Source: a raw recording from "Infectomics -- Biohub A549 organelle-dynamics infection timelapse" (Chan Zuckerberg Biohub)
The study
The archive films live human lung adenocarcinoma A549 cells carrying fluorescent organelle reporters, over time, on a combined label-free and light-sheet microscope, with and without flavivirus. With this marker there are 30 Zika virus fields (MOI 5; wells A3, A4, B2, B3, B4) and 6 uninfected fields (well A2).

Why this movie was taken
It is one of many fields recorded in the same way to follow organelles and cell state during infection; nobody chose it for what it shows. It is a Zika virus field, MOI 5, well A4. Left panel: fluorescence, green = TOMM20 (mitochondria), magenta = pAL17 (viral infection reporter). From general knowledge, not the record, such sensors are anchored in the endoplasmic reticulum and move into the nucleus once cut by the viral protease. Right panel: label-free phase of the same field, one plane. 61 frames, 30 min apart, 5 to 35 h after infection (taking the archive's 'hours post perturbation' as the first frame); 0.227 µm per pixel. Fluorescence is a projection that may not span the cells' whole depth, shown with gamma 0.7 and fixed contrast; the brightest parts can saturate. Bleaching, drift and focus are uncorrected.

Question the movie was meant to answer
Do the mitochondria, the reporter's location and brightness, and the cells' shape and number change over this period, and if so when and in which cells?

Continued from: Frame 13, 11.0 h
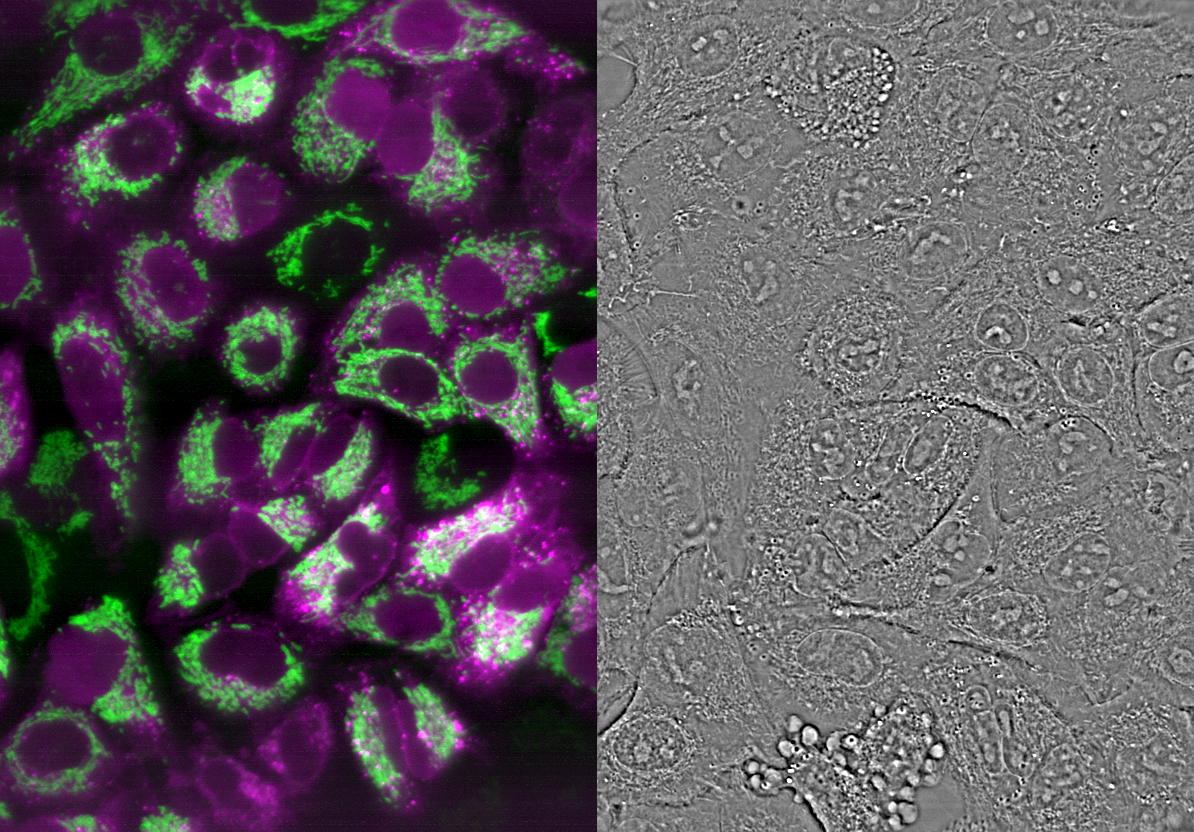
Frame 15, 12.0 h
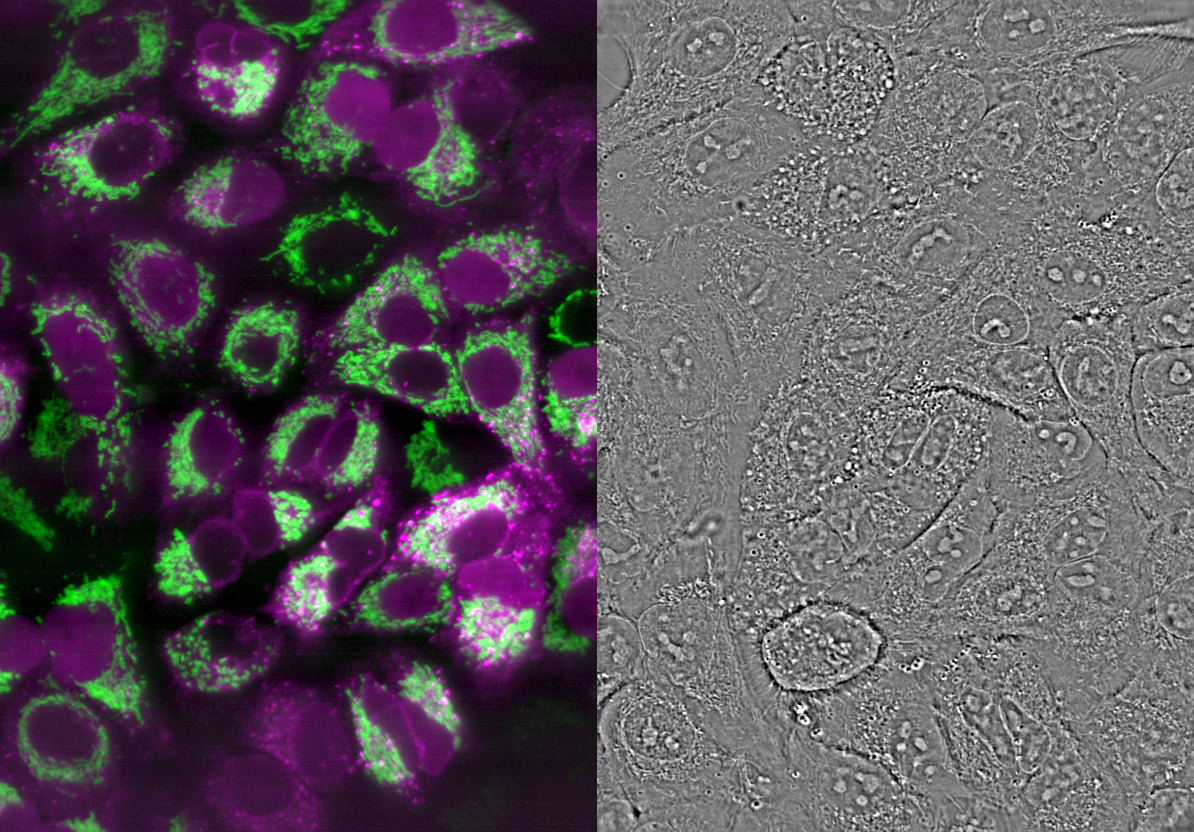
Nuclear filling spreads to more cells. In the lower member of the strongly expressing pair the nucleus fills by 11.5 to 12 h, while its neighbour of similar brightness keeps pAL17 in cytoplasmic puncta and the nuclear rim. The upper-right and touching upper nuclei hold their gain or keep rising, a nucleus at the right edge follows, and the nucleus of the oval cell beside the strong pair also brightens. The steps come one cell at a time and without division, as expected if each cell reaches effective protease levels on its own schedule.

The lower cell with little TOMM20 survived its blebbing and completed division. The blebs are gone by 11.5 h, and by 12 h two flattened, pAL17-positive daughters lie there, with nucleoli visible in phase. This rules out apoptotic fragmentation; the blebs were probably cortical contractions late in division.

Just above them, the large flat cell is entering mitosis. By 12 h it has drawn in to a raised oval and its mitochondrial ring has broken into short pieces. Prophase or prometaphase is the likely reading, although stress rounding remains possible. Other mitochondria stay threadlike, so protease onset does not visibly disrupt the network at first.

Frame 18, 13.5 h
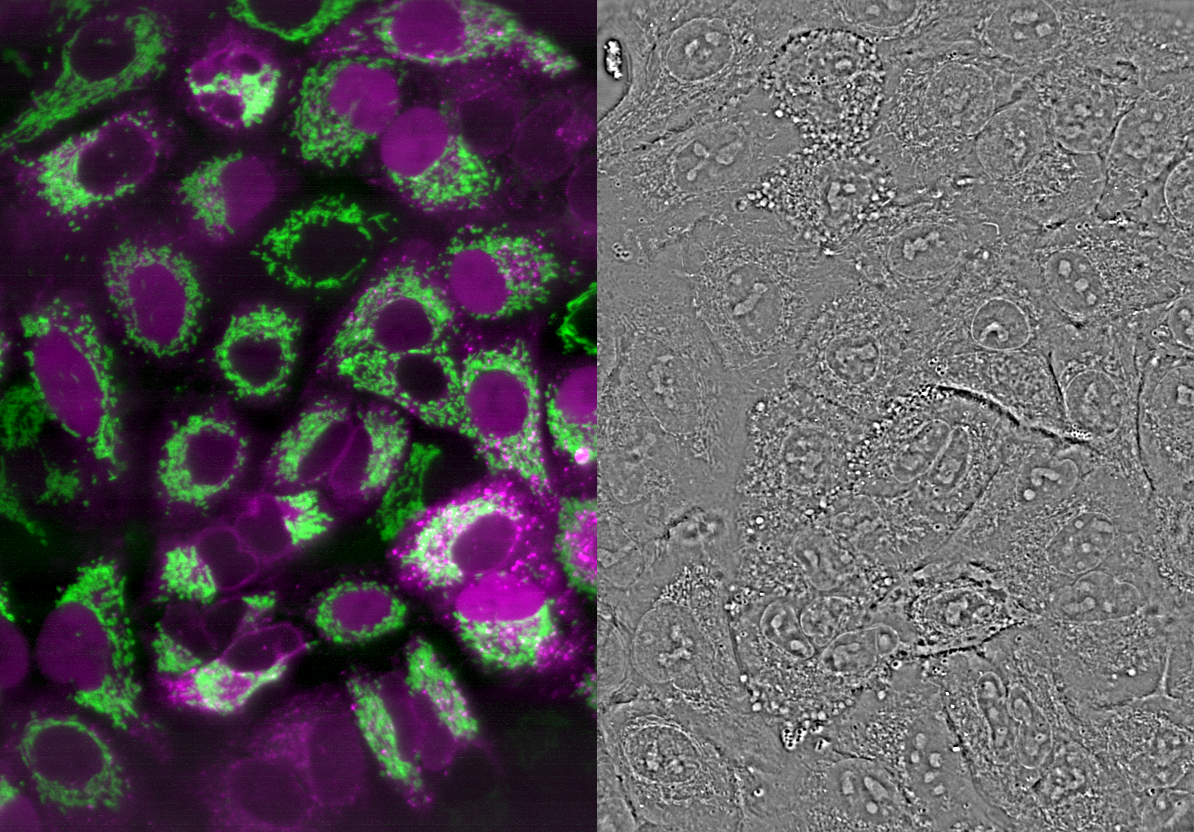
PAL17 now concentrates in a whole subset of nuclei. In the lower strongly expressing cell nuclear signal roughly doubles between 11 and 13.5 h. Both touching upper cells, two cells at the upper right and right edge, and the oval cell also have nuclei brighter than at 10 h, and two left-hand nuclei rise more weakly. Many cells gaining nuclear signal together, while central neighbours stay dark, fits protease cleavage better than focus or overlap.

The large flat cell below the dark gap was probably in mitosis and appears to have divided, making stress rounding less likely. Its raised oval shrank by 12.5 h, and by 13.5 h two nuclei with nucleoli occupy its place, with TOMM20 gathered in separate clusters beside them. Overlap with the bright pAL17 cell hid the split itself.

That bright cell, once blebbing, has crawled into this space, dragging its mitochondria and cytoplasmic reporter into a crescent around its nucleus, so its cytoskeleton and adhesion still work. The oval cell has narrowed and gained steep phase edges, but keeps an intact nucleus and mitochondrial ring, so retraction fits better than mitosis so far. Both granule-filled cells show more vesicles or blisters at their margins, suggesting stress.

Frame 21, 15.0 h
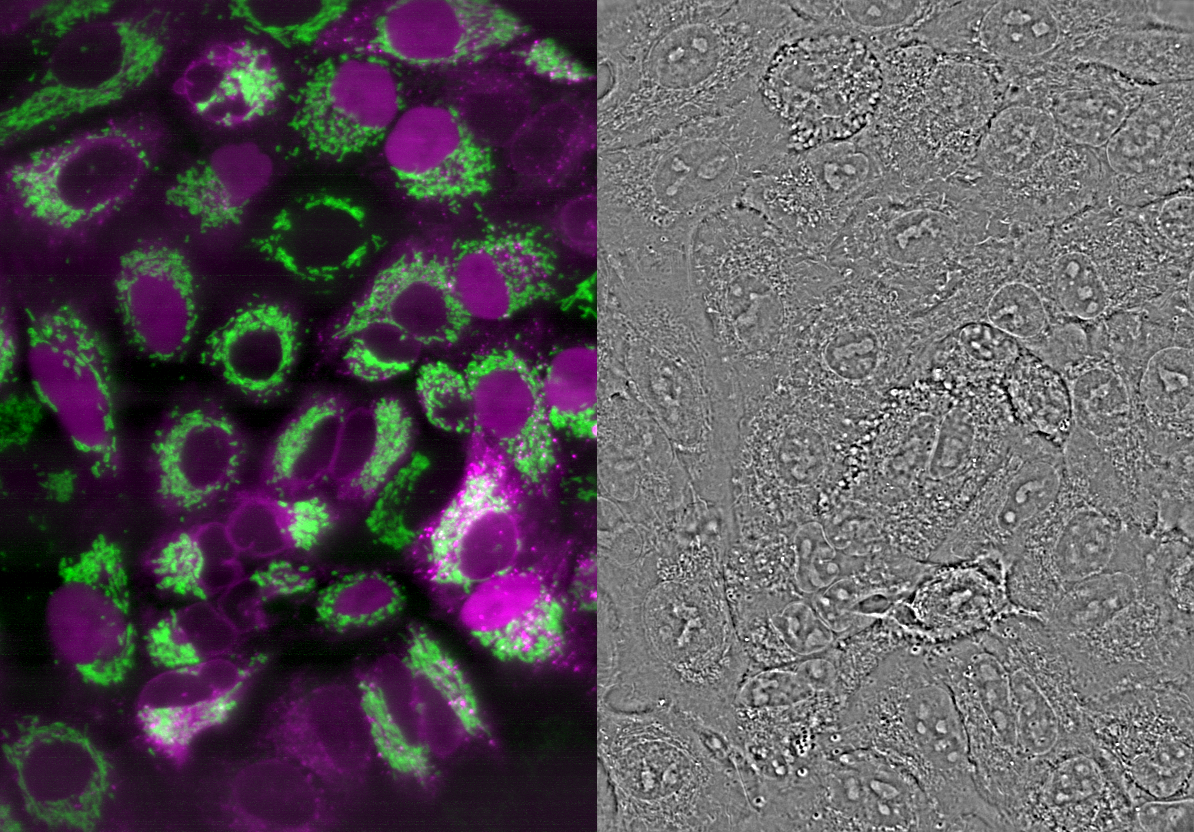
PAL17 filling is now established in many interphase nuclei. The strongly expressing cell's nucleus is brightest at 15 h, and both touching upper cells, three in the upper-right group and right edge, and a long left-hand cell also hold nuclei clearly brighter than their cytoplasm. Persistence through several frames argues against momentary overlap or focus, so protease release is the likely cause. The strong cell's equally bright partner still holds pAL17 mostly in its cytoplasm, so abundant reporter alone need not fill the nucleus. The responding cells keep perinuclear mitochondrial networks, without obvious collapse, so cleavage precedes any visible mitochondrial damage.

Cycling continues: the cell below the facing mitochondrial networks of the upper layer rounds by 14 h, its TOMM20 broken into scattered pieces. It divides by 14.5 h, and its daughters are re-forming perinuclear networks by 15 h.

The oval cell keeps its filled nucleus and mitochondrial ring despite steep edges, supporting retraction over mitosis. The lower granule-filled cell has lost most of its blisters and flattened, so its stress has eased; the upper one stays contracted.

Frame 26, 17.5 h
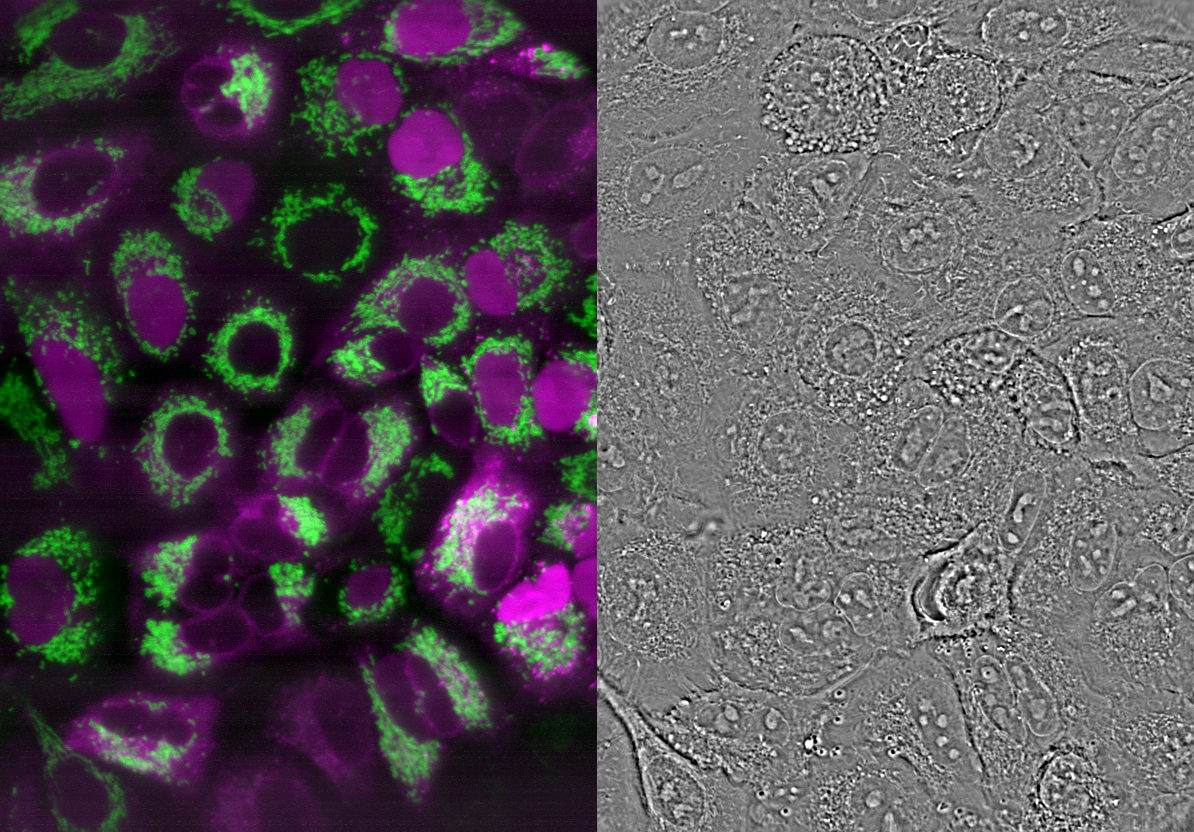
Nuclear pAL17 keeps accumulating. The strongly expressing cell holds it in its nucleus throughout 15.5 to 17.5 h against a much weaker cytoplasm, the second touching upper nucleus and the right-edge one brighten further, and a cell at the top edge newly fills from about 16.5 h. Protease cleavage is the best explanation, and onset is still spreading. The strong nucleus has become flattened and angular, perhaps squeezed by neighbours, while the mitochondria below remain a dense network. Its very bright neighbour still holds pAL17 in its cytoplasm and nuclear rim.

Stress remains local. In the upper granule-filled cell, mitochondria pack to one side of several rounded dark compartments outlined by pAL17. These look like lobes of one deeply folded nucleus, since the reporter rims resemble the nuclear envelope in neighbours; vacuoles are less likely. The oval cell opens and closes crescent-shaped spaces at its margin and its mitochondrial ring tightens, suggesting unstable adhesion rather than mitosis. At the lower left, a broad cell draws into a spindle, its mitochondria stretched along a thin process, as in retraction or migration. I see no clear new division, a lull after the earlier run of mitoses.

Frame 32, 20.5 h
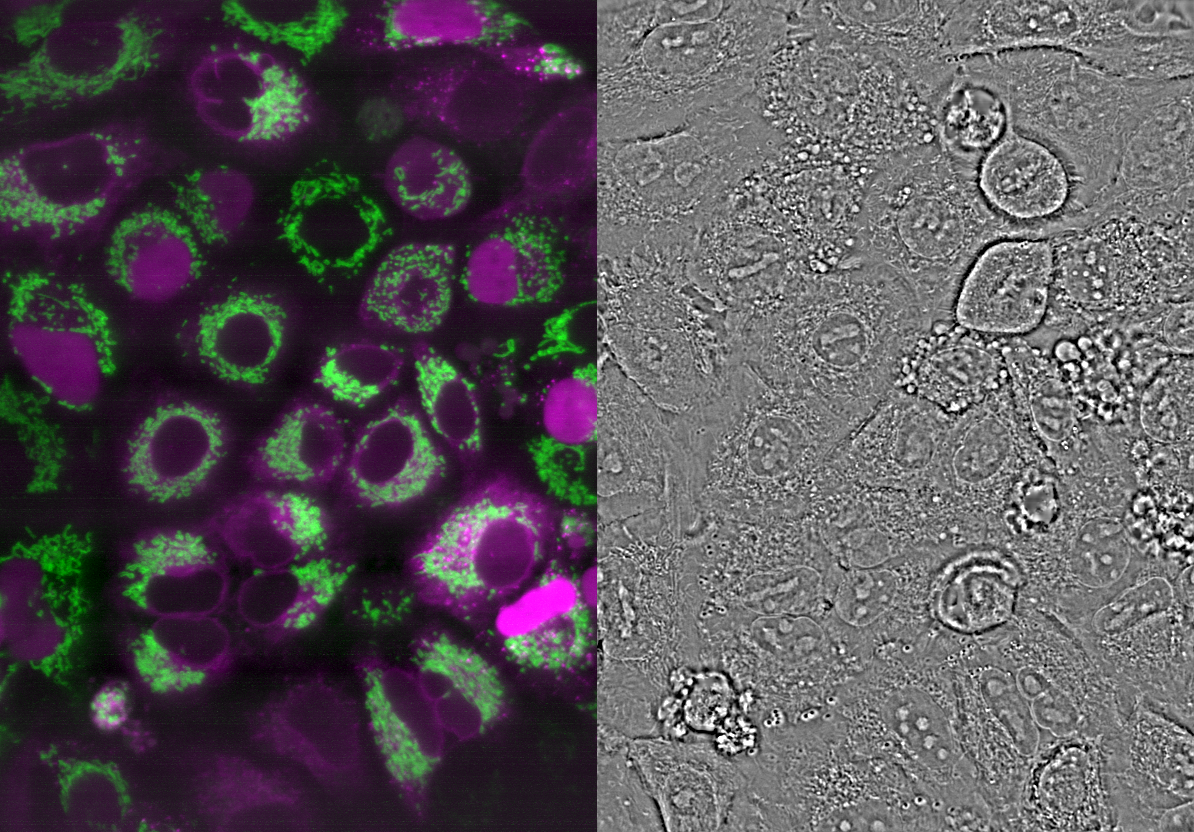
The layer has switched from mainly dividing to dividing and dying side by side. At least four cells collapse into blebbing bodies, probably by apoptosis: one of the two touching filled-nucleus cells beside the upper granule-filled one, and a pAL17-poor cell next to the strong pair, from about 18.5 h; the cytoplasmic-pAL17 cell at lower left by 19.5 h; and another filled-nucleus cell between 20 and 20.5 h. The lower-left casualty is the cell that blebbed and recovered before 8 h, so its early recovery did not save it. Infection could drive these deaths. The first touching cell collapsed about 8 h after its nucleus began to fill, but the strongly expressing cell survives with its nucleus squeezed into a bar, and a cell lacking reporter cannot be scored, so filling does not set the moment of death.

Two cells are rounding into mitosis by 20.5 h, their mitochondria scattered. One had a filled nucleus until 19.5 h; its pAL17 is dispersed by 20 h, as nuclear envelope breakdown would cause, not reversed cleavage.

The oval cell loses most visible TOMM20, through decline or rising out of the imaged depth. The upper granule-filled cell re-spreads, so its stress was partly reversible. Surviving flat cells keep threadlike mitochondria.

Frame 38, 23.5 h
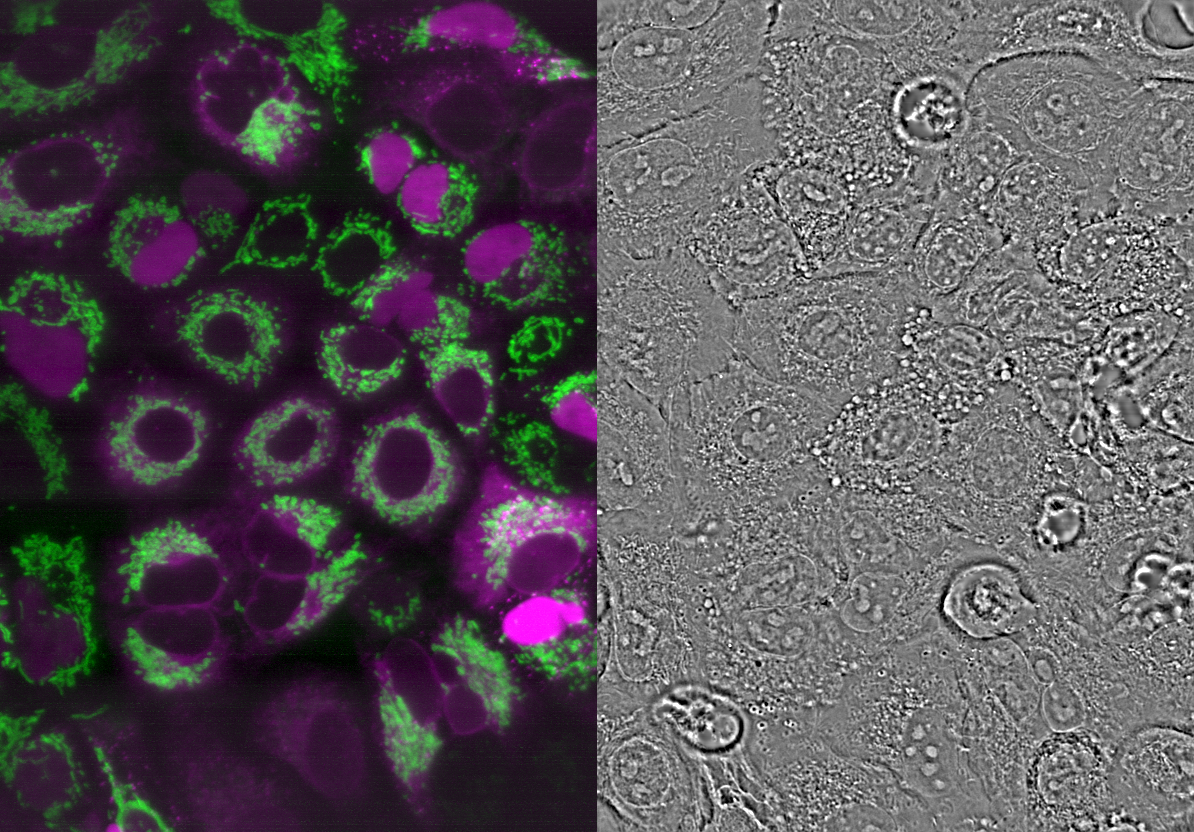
Proliferation outpaces new death in this interval: three cells complete mitosis, and I see no clear new blebbing collapse. The two rounded pAL17-positive cells divide by 21 and 21.5 h, and a cell with TOMM20 but little pAL17 rounds and divides by about 22 h. All three pairs flatten by 23.5 h, with mitochondria drawn back from scattered pieces into perinuclear rings and threads.

Both pAL17-positive pairs fill their re-formed nuclei, the upper within half an hour and the lower from about 22.5 h. This fits soluble, already cleaved reporter being re-imported after envelope breakdown, so inherited pAL17 may mark cleavage before division rather than new protease activity. Trapping at envelope closure is less likely, since filling persists.

The strongly expressing cell survives, its nucleus widening as squeezing eases, while its very bright neighbour stays cytoplasmic. The lower-left dead cell loses fluorescence by 22 h, probably through membrane leakage, leaving a phase-visible remnant. Most mitochondria remain threadlike.

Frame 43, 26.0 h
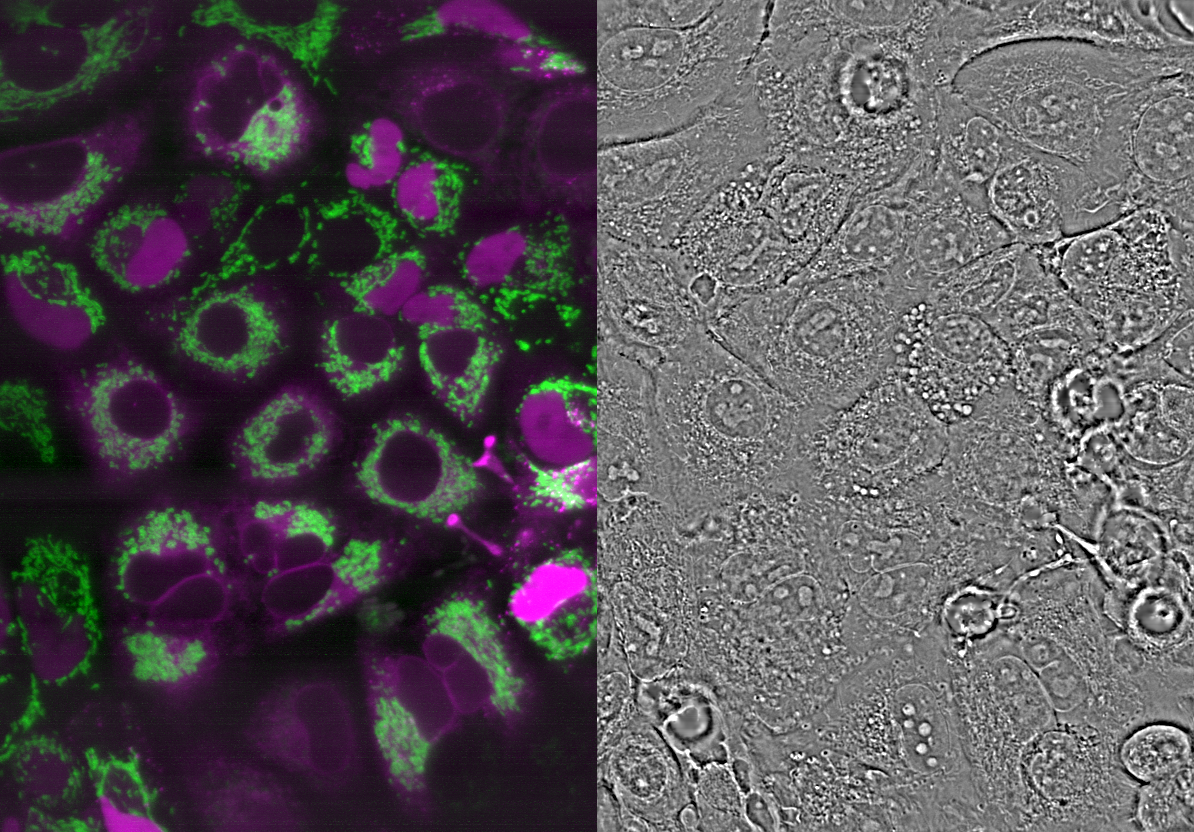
Death has returned alongside survival, and it takes the very bright, cytoplasmic-pAL17 partner of the strongly expressing cell. Still broad and flat at 24 h, it collapses within 30 minutes into a small blebbing body. By 25 h it is angular, its TOMM20 compacted among dense pAL17, and by 25.5 h mainly thin, beaded processes remain bright beside a rounded phase ghost. Apoptotic contraction followed by membrane leakage fits best. Its pAL17 stayed cytoplasmic until collapse, so nuclear filling is not required for death here; infection remains unproven.

The oval cell, rounded and with little visible TOMM20, blebs at 24 to 24.5 h and shrinks to a remnant. Its nucleus had filled at about 12 to 13.5 h, so here death followed filling by roughly half a day.

Next to them, the strongly expressing cell keeps its filled nucleus and mitochondria. Both divided pAL17-positive pairs also retain nuclear signal, supporting re-import of cleaved reporter, although one upper daughter's nucleus becomes notched. In the upper granule-filled cell, mitochondria curve around one deeply lobed nucleus with a reporter-lined envelope, and the cell stays spread. The central cells keep pAL17-poor nuclei and threadlike mitochondria, so no new protease onset is evident among them.

